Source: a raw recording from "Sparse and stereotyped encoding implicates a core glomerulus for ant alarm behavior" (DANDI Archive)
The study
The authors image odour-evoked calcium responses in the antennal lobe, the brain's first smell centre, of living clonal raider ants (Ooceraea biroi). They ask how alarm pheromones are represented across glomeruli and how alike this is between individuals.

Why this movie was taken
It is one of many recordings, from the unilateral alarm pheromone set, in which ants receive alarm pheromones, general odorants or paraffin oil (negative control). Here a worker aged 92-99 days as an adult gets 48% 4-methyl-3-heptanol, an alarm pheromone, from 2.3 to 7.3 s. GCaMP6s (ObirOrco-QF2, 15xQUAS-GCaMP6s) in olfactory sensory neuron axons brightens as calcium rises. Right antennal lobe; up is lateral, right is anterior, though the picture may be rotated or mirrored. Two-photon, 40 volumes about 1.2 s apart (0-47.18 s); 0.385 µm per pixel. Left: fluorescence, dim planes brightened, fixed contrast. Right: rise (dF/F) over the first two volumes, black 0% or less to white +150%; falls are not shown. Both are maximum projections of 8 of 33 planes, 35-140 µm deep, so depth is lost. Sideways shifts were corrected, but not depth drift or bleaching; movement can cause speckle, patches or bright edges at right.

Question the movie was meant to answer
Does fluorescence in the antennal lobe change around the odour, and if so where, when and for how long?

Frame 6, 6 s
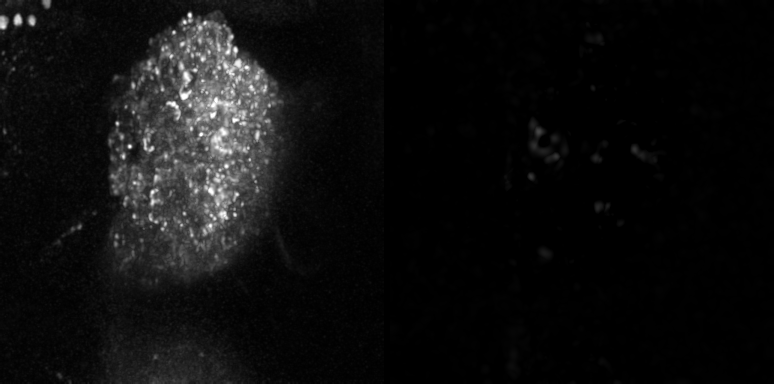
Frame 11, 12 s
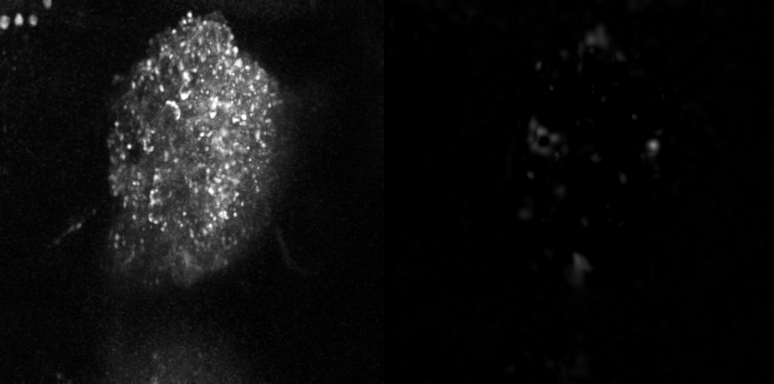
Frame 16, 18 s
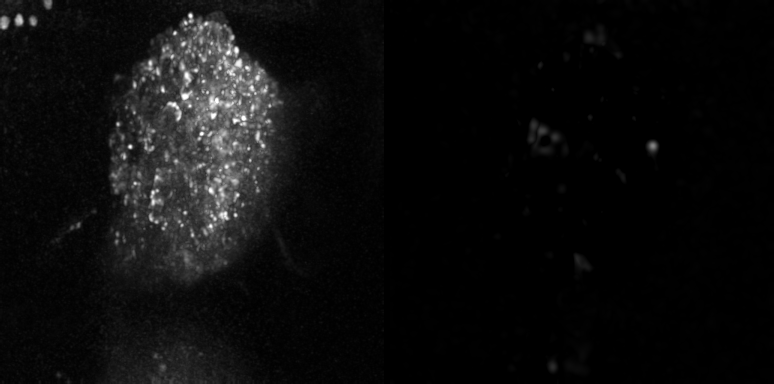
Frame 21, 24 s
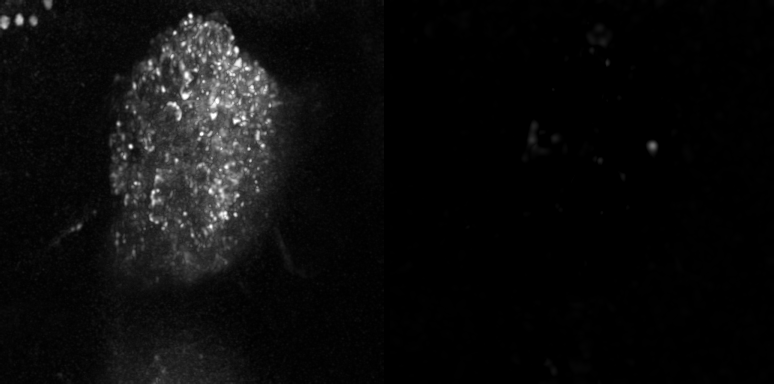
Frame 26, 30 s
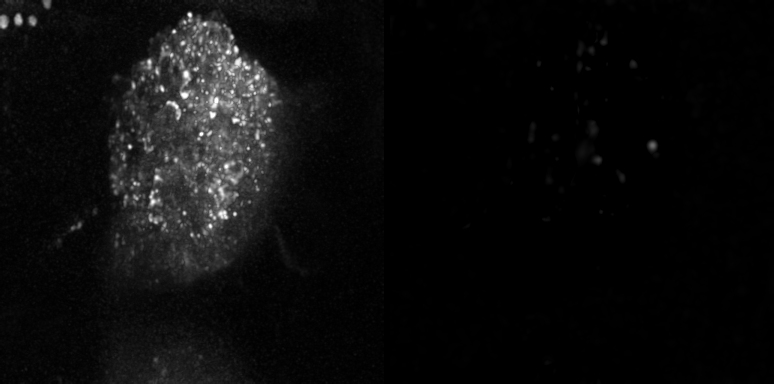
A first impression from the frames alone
Compact, delayed and prolonged rise in medial sensory terminals, the best candidate odour response. Seen: the site is blank for most of the odour, appears at about 8 s, is strongest at about 10 s and fades through about 22 s. It also brightens in the fluorescence view while surrounding axons dim. The notes report a matching patch in this ant's repeat, in its 4-methyl-3-hexanol recording and in another ant. Inference: sparse calcium entry into terminals of one or a few receptor types, outlasting the 5 s pulse by about 15 s. GCaMP6s decay alone is probably too fast for this, which suggests lingering pheromone or sustained firing. Stimulus-locked movement is not excluded.

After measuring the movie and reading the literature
Alarm scent lights one small antennal-lobe spot
In one ant, a spot about 6-9 micrometres wide at the edge of the first smell centre brightens near the end of a five-second alarm-scent pulse and stays bright for at least ten seconds, and it does so again in that ant's repeat; this is probably an ordinary smell response, though a no-scent control could not be checked.

No paraffin-oil trial, inert red reference or single-plane data could be opened, so the tests that would settle cause are missing.

What is seen is solid for one ant. At the medial margin of the antennal lobe a patch about 6 µm wide shows 0-2% rise through 7.3 s, 16% at 8.5 s, 29% at 9.7 s and none after about 23 s. It brightens in the fluorescence panel, from 0.90 to 1.38 of baseline, while the lobe dims; its step lies at the 99.93rd percentile of the lobe. In the same ant's repeat with 4-methyl-3-heptanol the very same pixel follows the same course (r = 0.95, 99.9th percentile), and none of 400 boxes elsewhere matched it. That is 2 of 2 heptanol recordings of this ant.

Beyond that the evidence thins. With 4-methyl-3-hexanol the pixel correlates at 0.82, or 0.65 after registration, but 41% of boxes elsewhere hold an equal match. In a second ant r is about 0.7, with 19% of boxes as good. In a third ant, a jittery movie, there is no rise at that place (r about -0.3). In a fourth, given 6-methyl-5-hepten-2-one, there is none either, but its site could not be placed. An earlier comparison of mine that picked the best medial point in each movie looked stronger than it should have.

Movement is not the favoured cause: surrounding texture changes slowly without a step at 7-10 s, and keeps changing while the patch fades. Yet the picture is a maximum over planes without depth correction, so a small repeated depth shift, or a response to airflow, remains possible. I put an odour-evoked rise in sensory terminals at about 80%.

'Delayed' and 'prolonged' need care. Other strong sites begin at about 7-11 s, although two in the main movie rise at 5-6 s. The group's later paper takes frames 1-5 as pre-response, frames 9-14 as peak, and describes a 3 s valve delay. An OFF response cannot be excluded. The tail lasts longer than displayed, with half-fall at 27.8 s after correction for lobe-wide dimming, but its cause is untested. Nor was the patch the strongest site in three other recordings.

The source paper could not be opened. Its title announces sparse, stereotyped encoding, and the follow-up reports a few alarm-responsive glomeruli and plots two with these 90-day data. Slow, stimulus-outlasting calcium is known in ant projection neurons and fly receptor axons. At most the position of this patch is new, and it may be one of theirs.

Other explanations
1) Stimulus-locked movement or depth shift, about 10%. For: depth was not corrected, the site is at the lobe margin, texture decorrelates slowly, and other sites share the slow time course. Against: no texture or shift step at 7-10 s; the patch fades while decorrelation continues; same pixel in the repeat. A depth shift repeated in both trials would pass these tests. 2) Airflow, valve or mechanosensory response, about 8%. For: no paraffin trial. Against: the later paper says each ant was first checked for a constant baseline under paraffin oil, for its own ants; ant D's lack of a rise is weak, as its site could not be placed. 3) Spontaneous activity, about 2%. Against: first clear rise at 7.3 and 8.5 s in the two heptanol trials. As to timing only: a true OFF response to odour removal, about 10%. For: onset coincides with the nominal end, and two other patches half-rise at 5-6 s. Against: other strong sites start at or after the nominal end; one pulse length; arrival not measured.

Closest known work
Nearest: PMC11265976 (opened): same species, sensor line, method, and 48% 4-methyl-3-heptanol; sparse responses in a few glomeruli matched across trials and individuals, area under the curve taken over frames 6-40. Differs: ants 2 weeks and 2 months old plus this dataset's 90-day data; no medial site named in the passages read. Left as new: at most the position of this one patch, which may be one of theirs. PMC2841603 (opened): Camponotus projection neurons; some responses peak after a 1 s odour ends and return over several seconds; other neuron type, ratiometric dye, general odours. PMC5960692 (opened): fly receptor-neuron axons show on, off and prolonged responses to 10 s odours; other species and odours. PMC6581506 (not opened, abstract seen): sustained calcium in fly receptor terminals. PMC9941220 (opened): 4-methyl-3-heptanol as alarm pheromone detected by the antenna; no lobe imaging in the passages read. PMC13733831 (opened, abstract only): spontaneous activity in pupal sensory neurons.

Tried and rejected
My first cross-movie comparison chose the brightest medial point in each movie and gave r = 0.78-0.95 in three movies. That selection inflates agreement; the fixed-pixel test keeps the same-ant repeat and weakens the hexanol and ant B matches. Template search: in movies other than the two heptanol ones of this ant, 0.5-3.3% of lobe pixels fit at least as well, so the slow shape is shared by many sites and by drift. Ant C as a repeat: rejected. Movement as sole cause: no matching step. Projection and display: the maximum over 8 planes merges depths and can switch planes, dim planes were brightened up to 5-fold and the baseline is two volumes, so size, single-glomerulus identity and true dF/F are not given, and a plane switch by depth motion cannot be excluded; the rise is present in both panels. The bright dot at (262,145) was not pursued.

